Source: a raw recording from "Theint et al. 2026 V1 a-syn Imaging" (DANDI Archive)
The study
Lewy body dementias involve alpha-synuclein aggregates in cortical neurons and impaired visual perception. Thy1-jRGECO1a mice were injected in primary visual cortex (V1) with alpha-synuclein pre-formed fibrils, which seed aggregates, or a control solution, then imaged awake through a cranial window over the following months.

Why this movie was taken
It is one of many recordings collected to compare spontaneous and visually evoked activity. Here the head-fixed mouse faces a black screen, with no visual stimulus, 4 months after injection; the file does not say which injection it had. Two-photon imaging, upper layers of V1. jRGECO1a brightens in neurons and their processes when they fire; it does not report aggregates. Left: fluorescence. Right: same field, dF/F against each pixel's 30th percentile in this clip, 0% (black) to +66% (white); faint flickering grain is photon noise. Pixels 1.1 µm. The clip is 59.6 s of a longer recording (raw frames 864-1463 of 3000, 10 Hz); 4 raw frames averaged, so 0.4 s per frame, blurring fast events. Rigidly aligned in plane; motion in depth remains; bleaching uncorrected; smoothed. It was not chosen for its content and may be uneventful.

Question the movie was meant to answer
Which cells or processes, if any, change in brightness without visual stimulation, when, for how long, and separately or together?

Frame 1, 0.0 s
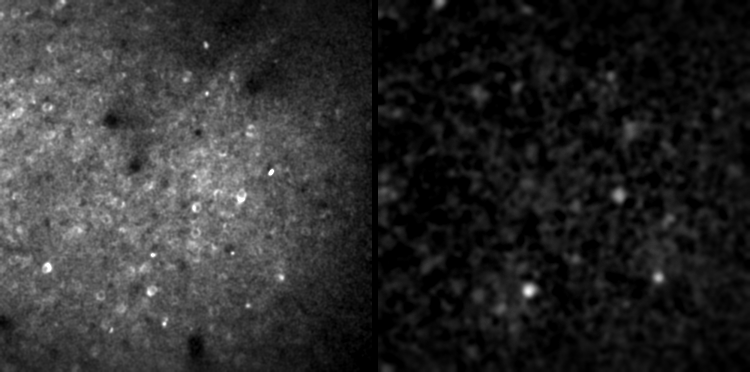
These are excitatory neurons in the upper layers of mouse V1, packed among one another's dendrites and axons. Thy1 drives jRGECO1a mainly in pyramidal cells. When a cell spikes, voltage-gated channels admit calcium, which binds the sensor and brightens it; in V1 of Thy1-jRGECO1a lines the signal then halves in roughly 0.1-0.2 s (PMC6181368), so a short burst can be nearly over one or two frames later. Many somata appear as rings because the indicator carries a nuclear export signal (PMC6181368) and is largely kept out of the nucleus. The haze between them is neuropil, and the dark gaps are probably blood vessels, which carry no indicator and absorb light.

With only a black screen, firing must come from recurrent cortical circuits, thalamic input and behavioural state. The recording asks how this ongoing activity is organised four months after injection, whether fibrils or control; aggregates themselves are not visible.

At this moment activity is sparse. Three cells in the central and lower field, plus one at the upper edge, stand well above their own baselines, while most neurons and the neuropil stay near baseline. Several of the brightest profiles show no rise, so their brightness probably reflects high expression, steady calcium, autofluorescence or indicator stored in lysosomes, which is known in these lines (PMC6181368). One frame cannot tell whether the active cells began firing together.

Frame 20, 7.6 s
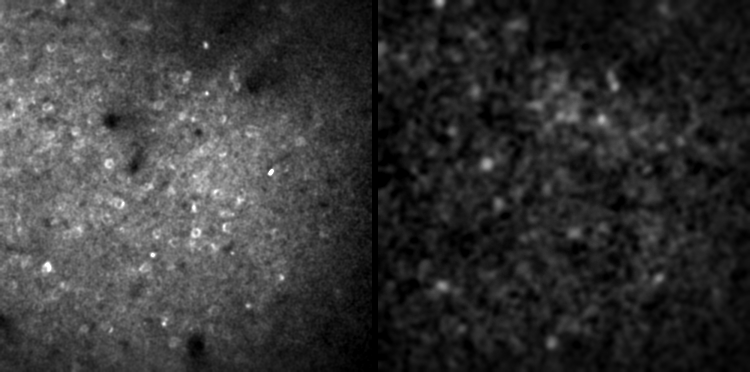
Neurons are firing in brief, separate bouts, with the active set turning over within a second or two. The three central and lower cells seen first have faded by 0.8 s, and an upper-field cell fires strongly at 1.6 s. One neuron just below a presumed vessel rises modestly at 1.2 s, returns to baseline by 2.0 s, then fires a stronger burst at 2.4 s that clears by 3.6 s. Two neighbours in the upper field peak at different times: one fires from 5.2 to 6.0 s, while the other is raised from 2.0 to 3.2 s and peaks again at 6.4-6.8 s. Their proximity therefore does not enforce joint firing. The strongest late burst comes from a cell toward the side edge at 6.8 s.

The neuropil has its own faster, shared rhythm: it rises across the field to about 9% above its typical level at 4.4 s and is back by 4.8 s. In V1, neuropil signals sum many axons and dendrites and vary coherently over at least 200 µm (PMC5519560), so shared input is the likely source. By 7.6 s it is mildly raised again, most in an upper patch. The brightest compact profiles stay steady, supporting a non-spiking source for their signal and showing that the tissue holds its depth.

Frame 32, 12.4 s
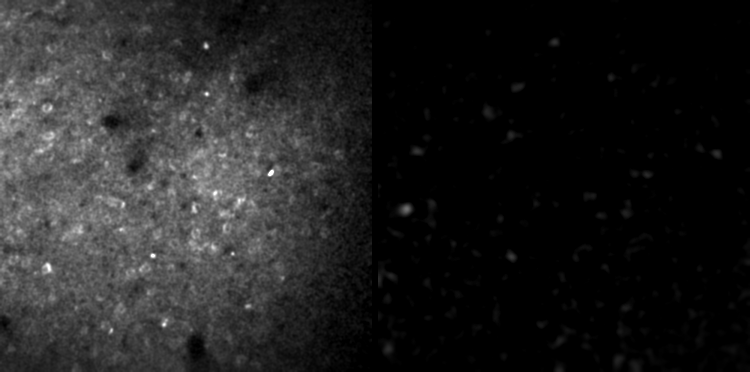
Two neighbouring neurons in the central-lower field fire together, in contrast to the earlier neighbours whose peaks were staggered. Both are near baseline at 10.0 s and strongly raised at 10.8 s; by 11.6 s the upper one has faded and the lower keeps a weak remnant, as expected for calcium clearing after short bursts. Shared input or a direct connection could explain the pairing, but one joint event could also be chance. As the pair decays, another ring-shaped soma across the lower field peaks at 11.2 s. Some neurons fire in repeated bouts: a central cell active in the opening frames fires again at 8.8 s, and the cell beside the upper presumed vessel, last raised at 6.4-6.8 s, is raised at 9.6-10.4 s and at 12.0 s.

At 12.4 s the neuropil falls about 7% below its typical level across the field. Somatic rings and vessel gaps stay in place and the compact steady profiles keep their full brightness, so neither a depth shift nor a loss of light explains it. This is probably a real, brief lull in shared input. A cell near the side edge begins to rise against it, so local firing has not stopped.

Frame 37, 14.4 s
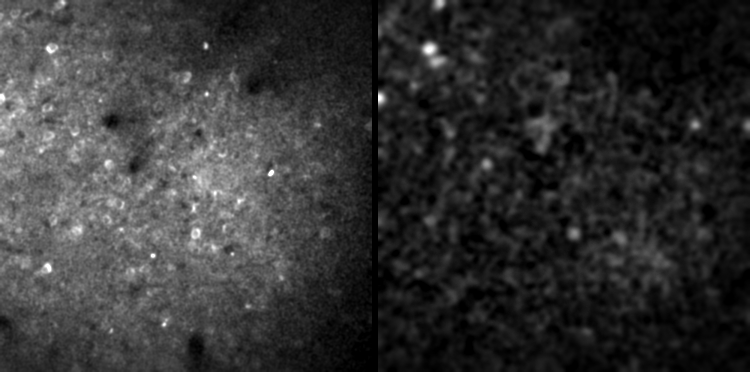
Firing builds again in a few neurons as the lull in the neuropil ends. Neuropil fluorescence is slightly above its typical level by 13.2 s. The cell near the side edge that rose during the lull peaks at 12.8 s, keeps about half its rise through 13.6 s and is at baseline by 14.0 s. That course outlasts a single transient, so it probably fired repeatedly while its surroundings were quiet. Another lower-field cell fires briefly at 13.2 s.

At 13.6 s no neuron stands out strongly. By 14.0 s a ring-shaped soma in the upper field brightens and a cell at the side edge begins to rise; both are stronger at 14.4 s, when an immediate neighbour of the first, a cell at the top edge and several weaker, scattered somata have also risen. This loose, staggered recruitment, over mildly raised neuropil, suggests shared drive, possibly a change in behavioural state. The rises are well above baseline and the tissue stays in place, which favours spiking. A faint neuropil patch near the vessels may be local input to fine processes.

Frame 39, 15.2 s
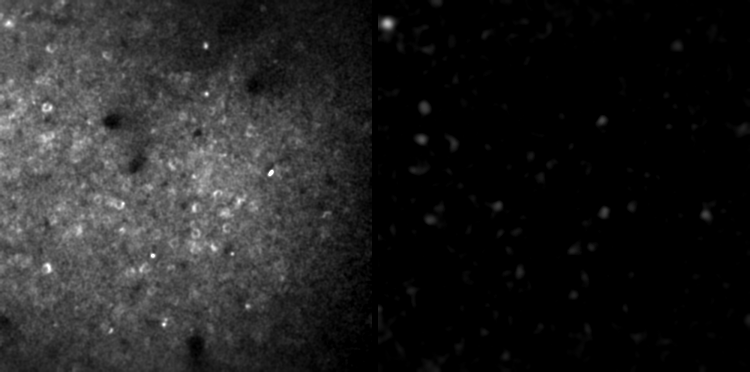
The network falls quiet together, just after the staggered recruitment. By 14.8 s neuropil has dropped about 6% below its typical level across nearly the whole field, and it is lower still at 15.2 s. The compact steady profiles stay fully bright and vessel gaps and quiet rings hold position, so this is probably a genuine lull in shared input and not a change of plane.

The upper-field pair and the side-edge cell lose more than half their rise by 14.8 s and are at baseline by 15.2 s. Such stepwise halving is what calcium clearance predicts when spiking stops: in V1 of these mouse lines the sensor's half-decay is only 0.1-0.2 s (PMC6181368). Their bursts were therefore short, ending at about 14.4 s.

The scattered modest rises at 15.2 s are too weak to call joint firing. A cell in the upper corner, also active near 4.8 and 10 s, rises strongly from baseline against the dim neuropil and has probably spiked. One cell can thus fire through a population lull. A fall in arousal or a movement could produce the lull, but the mouse's behaviour is not shown.

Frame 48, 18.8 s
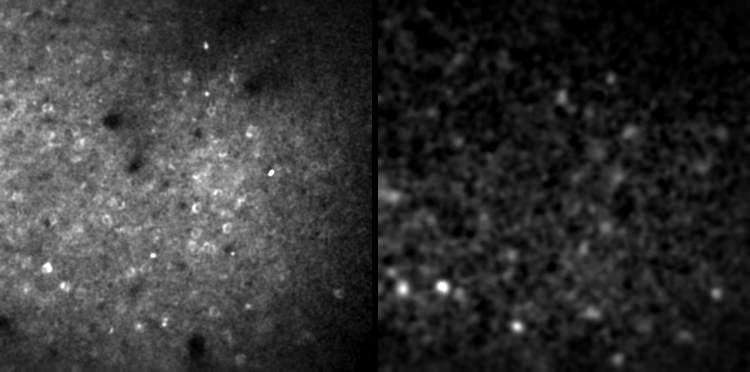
Neurons return to brief, shifting bouts, ending with three cells in the lower field firing together. The neuropil is back near its typical level by 15.6 s, so the lull lasted under a second. Modest rises then move between small groups: a central soma and scattered others at 15.6-16.0 s, neighbours in the upper field at 16.4 s, and at 16.8 s a cell near the upper of the two central vessel gaps, with another at the lower edge. None lasts long, so no one group dominates.

At 17.6-18.0 s the neuropil dims again by 6-7% across the field and hardly any soma is raised. Compact steady profiles hold their brightness, so this is probably another brief lull in population activity. As the signal recovers, one lower-field cell is raised at 18.4 s and strong at 18.8 s, when two others farther along the lower field rise from near baseline to similar strength within one frame. The neuropil is raised most in the lower field at that moment, so shared, partly regional input may have recruited all three, although one coincidence could be chance.

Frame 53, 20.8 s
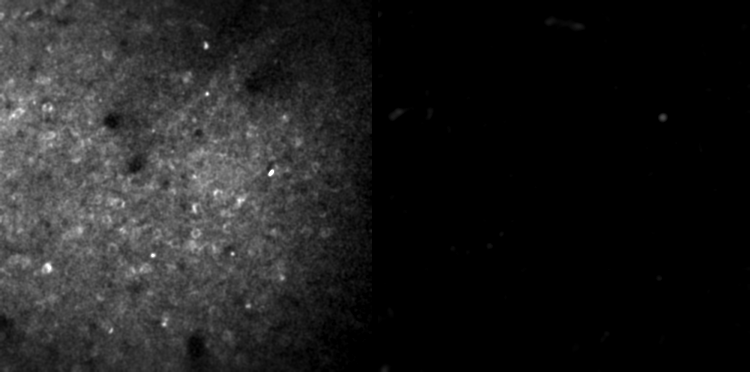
Neurons again fire one after another rather than as a group, until a sharp lull stops nearly all of them. Of the three lower-field cells, one fades stepwise through 19.2 and 19.6 s while the other two are down to a third or less by 19.2 s. The fast falls fit calcium clearance after short bursts, and the slower one suggests a few more spikes, so the case for joint firing stands.

A cell near the lower edge is strongest at 19.2 s. Another, near the steady bright profile in the central field, rises at 19.6 s, peaks at 20.0 s, is still moderately raised at 20.4 s and is silent by 20.8 s. A soma below the central vessel gaps brightens at 20.0 s and is little weaker at 20.4 s, just as a cell in the upper field rises strongly.

At 20.8 s neuropil falls to about 11% below its typical level almost everywhere, and the active somata lose most or all of their signal. Rings and vessel gaps stay in place and compact steady profiles keep full brightness, so this is probably a true, very brief silence of shared input. The upper-field cell still stands out as its calcium clears.

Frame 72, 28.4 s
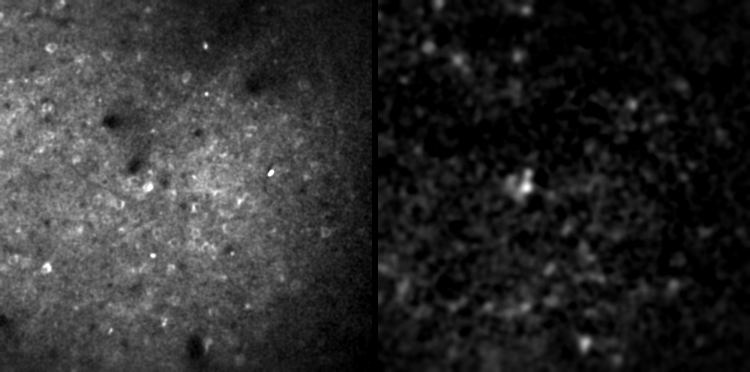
Neurons keep firing in short bouts that pass between small sets, with clustered bouts at 24.4 and 27.2 s. Neuropil is back near its typical level by 21.2 s, so the lull lasted under a second. An upper-field soma is active from 21.2 to 22.0 s and overlaps with a distant lower-field soma at 21.6-22.4 s; a cell beside the lower central vessel gap follows at 23.2-23.6 s. At 24.4 s five scattered somata rise together from near baseline, one at the side edge strongest, and most have faded by 25.2 s. A central ring-shaped soma fires at 25.6-26.0 s, joined by a top-edge cell at 26.0-26.4 s. The neuropil is about 6% low at 26.0 s, so single cells can burst hard while shared activity is weak.

By 27.2 s a tight group of central-lower somata is raised together, with two cells toward the side edge and a modest, widespread neuropil rise strongest in the lower field. Shared input could drive both. Nearly all have faded by 27.6 s, as calcium clearance predicts. At 28.4 s a soma below the vessel gap and its immediate surroundings brighten, perhaps including proximal dendrites or a neighbour, with weaker rises in the upper field.

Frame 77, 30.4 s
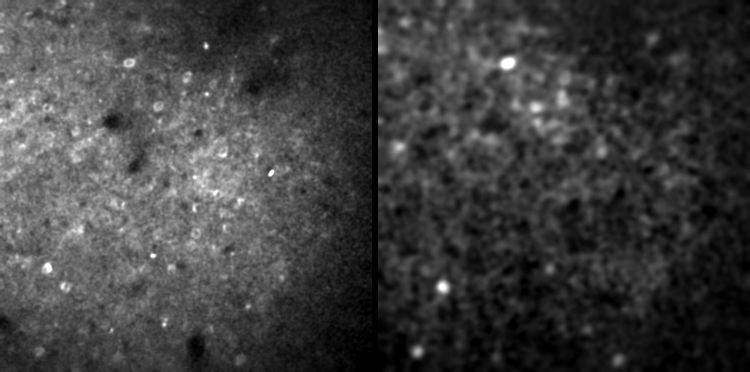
Neurons now fire in bouts of clearly different length, and a broad rise joins them at the end. The soma below the vessel gap fades stepwise, still faintly raised at 28.8 s and near baseline by 29.2 s, fitting a short burst. A cell in the upper corner, faint at 28.4 s, is strong at 28.8 s, dips, rises again at 29.6 s and is near baseline by 30.4 s. That course outlasts a single transient and includes a second rise, so it spiked repeatedly. This is the cell that led the upper-field pair at 14.4 s. Its close neighbours brighten mainly at 28.8 s.

In the lower field, three cells stand out in turn, at 28.8, 29.2 and from 29.6 s; the last, which also fired at 18.8 and 22.0 s, stays raised through 30.4 s. Their order could be chance.

From 30.0 s the neuropil rises across the field, to about 11% above its typical level by 30.4 s and most in the upper field, where one ring-shaped soma goes from weak to intense and a few neighbours rise modestly. The strongest somata and the diffuse signal sit together, so shared input to the upper field is the likely drive.

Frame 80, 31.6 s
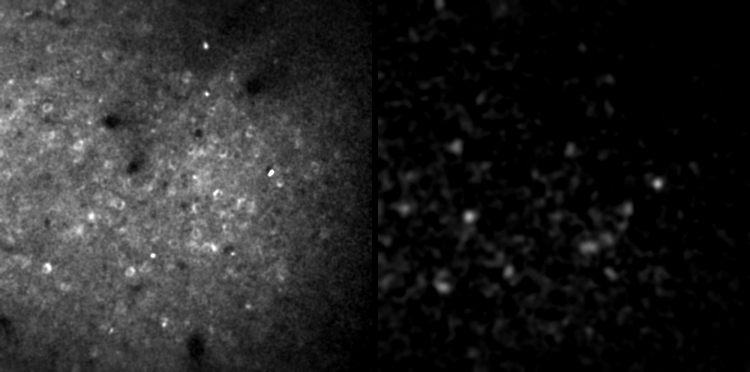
The broad rise peaks in the largest joint recruitment so far, then subsides within about a second. At 30.8 s neuropil is about 11% above its typical level and around ten somata are raised together: a loose row between the upper-field soma, already weaker, and the vessel gap beyond it, a cell near each side edge, and scattered others. One side-edge cell is intense. Many cells and the neuropil rising at once point to shared drive, possibly a change in arousal, which the movie does not record.

Most of the upper-field row is down to a third or less by 31.2 s. That is the speed expected of calcium clearance, since the sensor's half-decay in V1 of these mouse lines is 0.1-0.2 s (PMC6181368), so these were short, nearly simultaneous bursts. The intense side-edge cell falls by about the same proportion but from a higher peak, so it stays visible longer. The lower-field cell, active since 29.6 s, remains raised to 31.6 s, consistent with repeated spikes.

By 31.6 s neuropil has slipped slightly below its typical level, most in the upper field. Two new cells, one beside the steady bright profile, rise as the group fades, so firing passes on to other neurons.

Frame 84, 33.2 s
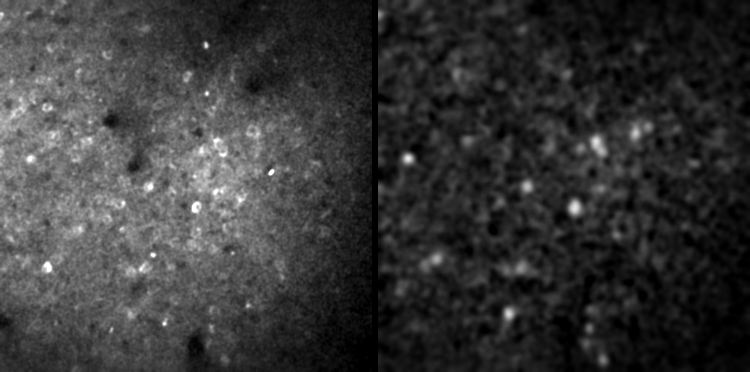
Neuronal activity recovers from a shallow dip, with one early cell followed by a scattered group. At 32.0 s the neuropil is about 4% below its typical level; it recovers at 32.4 s and is about 6% above by 32.8 s. Compact steady profiles do not follow this swing, so it probably reports shared activity falling and returning. The newly raised cell beside the steady bright profile keeps its rise through 32.0 s and fades by 32.4 s, a short bout of two or more bursts. The lower-field cell that rose with it at 31.6 s stays raised through 32.4 s.

A side-edge cell, faint at 32.4 s, becomes intense at 32.8 s and begins to decline by 33.2 s, consistent with a short burst; another cell low on the same side fires only at 32.8 s. By 33.2 s a central ring-shaped soma is also strong. Its ring was already visible at 32.4-32.8 s without a marked rise, which favours spiking over arrival in focus. A soma just below the vessel gaps is raised at 32.8 and 33.2 s.

Upper-central somata and several lower cells join at 33.2 s. The group spans the field while the neuropil is raised, so shared input could recruit it.

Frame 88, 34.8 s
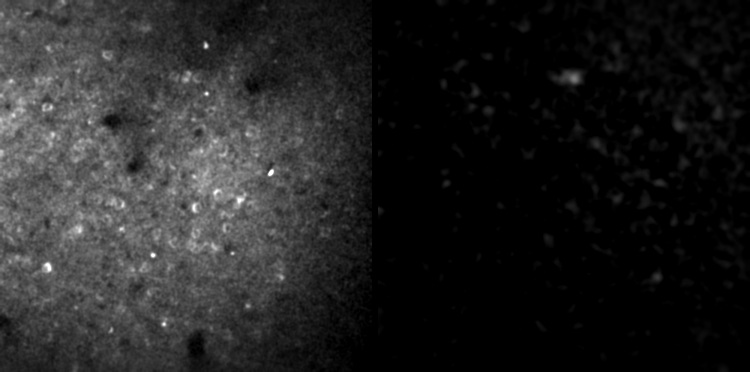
Neurons from the scattered group fall silent and a different, smaller set takes over, before the whole population dips. The central ring-shaped soma and one upper-central soma hold their peak at 33.6 s, joined by two lower-field cells and the side-edge cell that was intense at 30.8 s, while the opposite side-edge cell and the soma below the vessel gaps have largely faded. The group's bursts thus overlap without ending together.

By 34.0 s these strong rises are down to roughly a third to a half of their peaks, and weaker still at 34.4 s. With a half-decay of 0.1-0.2 s in V1 of these mouse lines (PMC6181368), that is ordinary calcium clearance, so firing in these cells stopped at about 33.6 s. The neuropil stays raised, and two other central somata, one faint at 34.0 s, brighten by 34.4 s along with an intense upper-field cell with a diffuse halo, possibly nearby neuropil.

At 34.8 s neuropil drops to about 6% below its typical level, with compact steady profiles still fully bright, probably another brief lull. The central pair has cleared and the upper-field cell keeps about a third of its rise, as expected after a larger burst.

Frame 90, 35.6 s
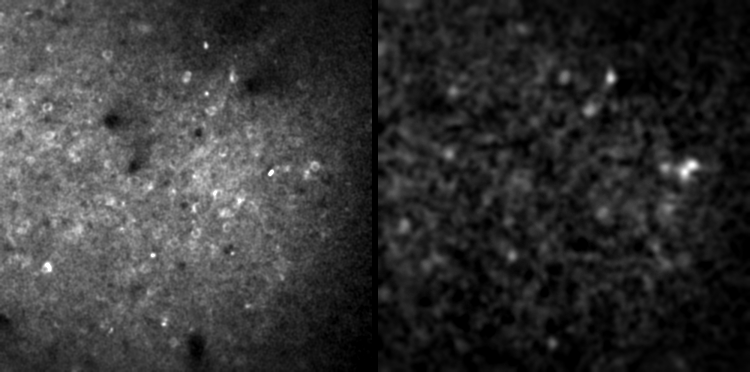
Neurons resume firing in small local sets as the brief lull ends. Neuropil recovers by 35.2 s, first in the upper field, and is about 5% above its typical level by 35.6 s.

An upper-field soma goes from baseline at 34.8 s to intense at 35.2 s and loses half its rise by 35.6 s. A sharp onset followed by halving in one frame is the course of a short burst, and its ring probably seemed absent before only because the cell was quiet.

Near the side edge, the ring-shaped cell that fired at 30.8 and 33.6 s is moderately raised at 35.2 s and joins an adjacent profile as an intense pair at 35.6 s. Three bouts in five seconds, with quiet frames between, make this one of the more excitable cells in the field; its neighbour's rise suggests shared drive. A tapered profile beside the upper-field vessel gap, active several times since 2 s, also strengthens, possibly a soma with a proximal dendrite. The earlier haloed upper-field signal has faded to a weak remnant.

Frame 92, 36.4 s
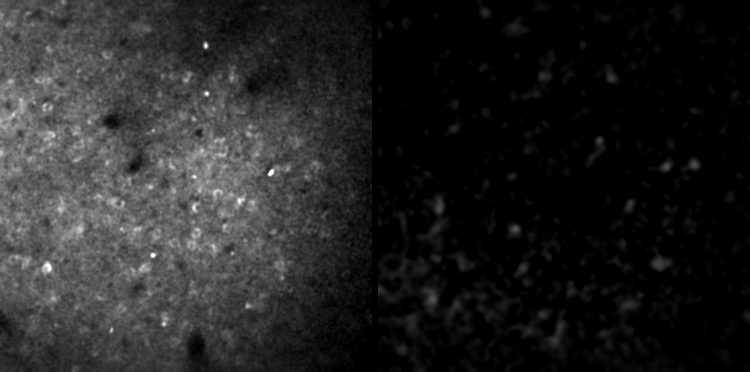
Population activity ebbs again, and no neuron starts a strong new bout. Neuropil falls from its raised level by 36.0 s and is about 4% below typical by 36.4 s, with the upper and central field dimming more than the lower field. Vessel gaps hold position, the compact steady profiles keep their brightness and neighbouring parts of the field do not shift relative to one another, so tilting or deformation of the tissue is unlikely. The uneven loss probably reflects shared input falling more in one part of the field than another.

The side-edge pair falls from intense to about half at 36.0 s and to a faint remnant at 36.4 s, and the tapered profile beside the upper-field vessel gap drops to near baseline by 36.0 s. Both fit calcium clearance after spiking stopped at about 35.6 s. Because the pair was already moderately raised at 35.2 s, its bout lasted roughly half a second.

A faint elongated central signal at 36.4 s is too weak to assign to a process.

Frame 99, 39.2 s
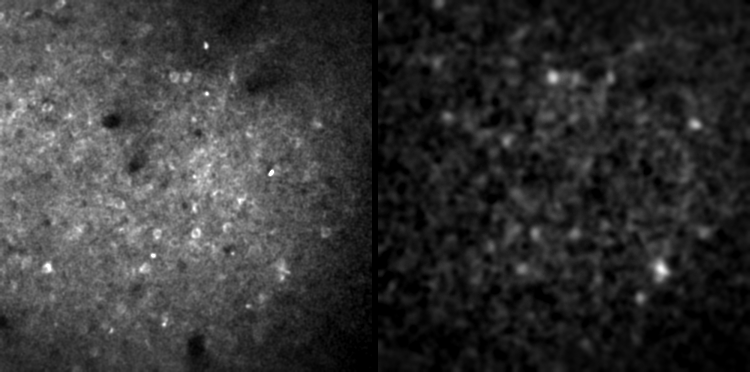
Neurons resume firing in small, changing sets after another swing in the neuropil. At 36.8 s the regional pattern reverses: upper-field neuropil and a few adjacent somata, one strong, rise while much of the lower field stays low, and the contrast is largest at 37.2 s. The tissue does not shift or distort during this swing, so the upper and lower field probably receive partly separate shared input. By 37.6 s nearly the whole field is about 8% below its typical level with compact steady profiles unchanged, probably a brief general lull.

Two separated lower-field cells are strong at 38.4 s, weaker at 38.8 s and near baseline by 39.2 s, overlapping bursts followed by calcium clearance; a third rises nearby at 38.8 s. The tapered profile beside the upper-field vessel gap is raised over the same period.

At 39.2 s, with the neuropil raised, a different lower cell near the side edge becomes intense, its irregular outline perhaps including proximal dendrites. A cell near the upper side edge and one of two adjacent upper-field rings also rise, while the second ring changes little. Neighbours again need not fire together.

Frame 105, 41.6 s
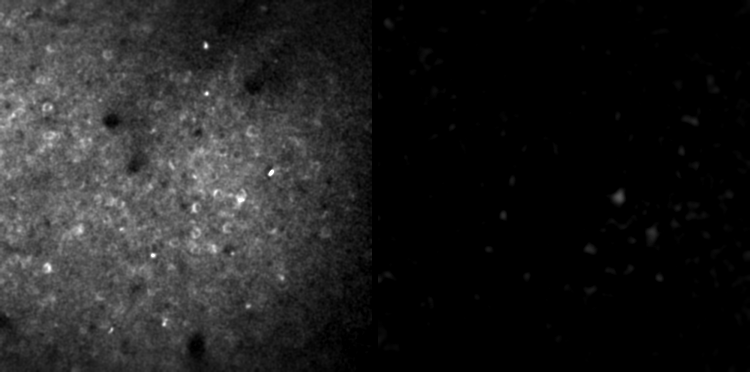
One neuron in the central-lower field fires the clearest burst here, just before the population dips. It and a close neighbour rise modestly at 40.8 s; by 41.2 s it is strong while the neighbour is back near baseline, so any shared onset did not lead to shared firing. This site also fired at 0.0 and 8.8 s, so the same cell is probably being recruited repeatedly. It keeps part of its rise at 41.6 s although neuropil has fallen about 9% below its typical level almost everywhere. Compact steady profiles stay fully bright, so this is probably a real lull, and the cell's fall is calcium clearing.

Earlier, the intense lower cell near the side edge and the upper-field ring drop to faint remnants by 39.6 s, as expected after bursts confined to about one frame. A cell near the upper side edge stays as bright at 39.6 s as at 39.2 s, which needs continued spiking, then clears by 40.0 s.

At 40.4 s lower-field neuropil is mildly raised while the top is dim, again suggesting regional differences in shared input.

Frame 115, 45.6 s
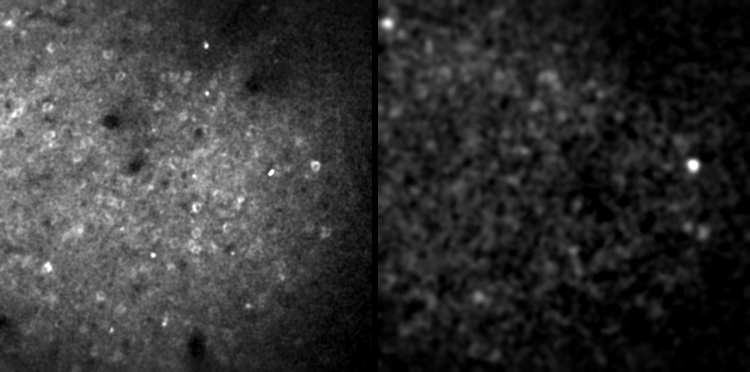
The population rebounds for one frame, then enters the deepest lull so far and recovers with neurons firing in turn. At 42.0 s neuropil is back slightly above its typical level and a few scattered somata fire, including a second small rise in the central-lower cell. By 42.4 s neuropil is about 13% below typical and no soma is strongly raised. It stays low through 43.2 s, over a second in all. Compact steady profiles keep full brightness and rings and vessel gaps stay in place, so this is probably true quiet.

Firing restarts before the neuropil has fully recovered: a lower-field cell fires at 43.2 s, and a ring-shaped soma below the vessel gaps is intense at 43.6 s and near baseline by 44.4 s, its ring still visible, as in a burst followed by calcium clearance.

A cell at the side edge stands out at 44.4 s. At 44.8 s a soma just below the lower central vessel gap and a cell toward the opposite side are strong, and both have cleared by 45.2-45.6 s. A close neighbour of the latter, the repeatedly active side-edge cell, becomes intense at 45.2 s and stays so at 45.6 s, when an upper-corner cell joins it and upper-field neuropil is mildly raised.

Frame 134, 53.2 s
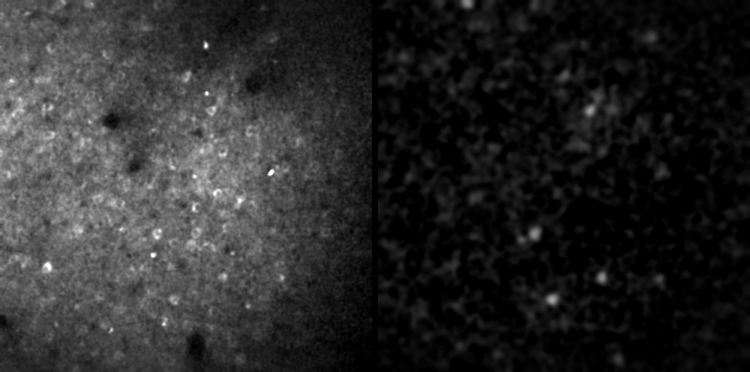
Neurons continue in separate bouts, and the side-edge cell fires repeatedly. After its intense bout at 45.2-45.6 s it decays through 46.4 s, rises moderately again at 46.8 s, is quiet from 47.6 to 48.4 s, then stays raised from 48.8 to 50.0 s with an intense peak at 49.6 s, and rises once more at 51.6 s. The tissue holds its position throughout, so the gaps are real pauses in spiking.

Elsewhere, the upper-corner cell remains active until 46.8 s, a lower-field cell fires at 46.0-46.4 s, and another lower cell fires only at 46.8 s. No cell stands out strongly at 48.0 s. At 49.6 s several upper-central somata, two of them already raised at 48.8 s, and a distant lower soma brighten with the side-edge cell while the neuropil is about 8% above its typical level, so shared drive probably recruits them. Different scattered sets follow at 50.8 and 51.6 s.

By 52.0 s neuropil has dropped about 4% below typical, mostly in the lower field, a mild regional dip. At 53.2 s, with neuropil near its typical level, three lower somata and one upper soma rise moderately, consistent with small bursts.

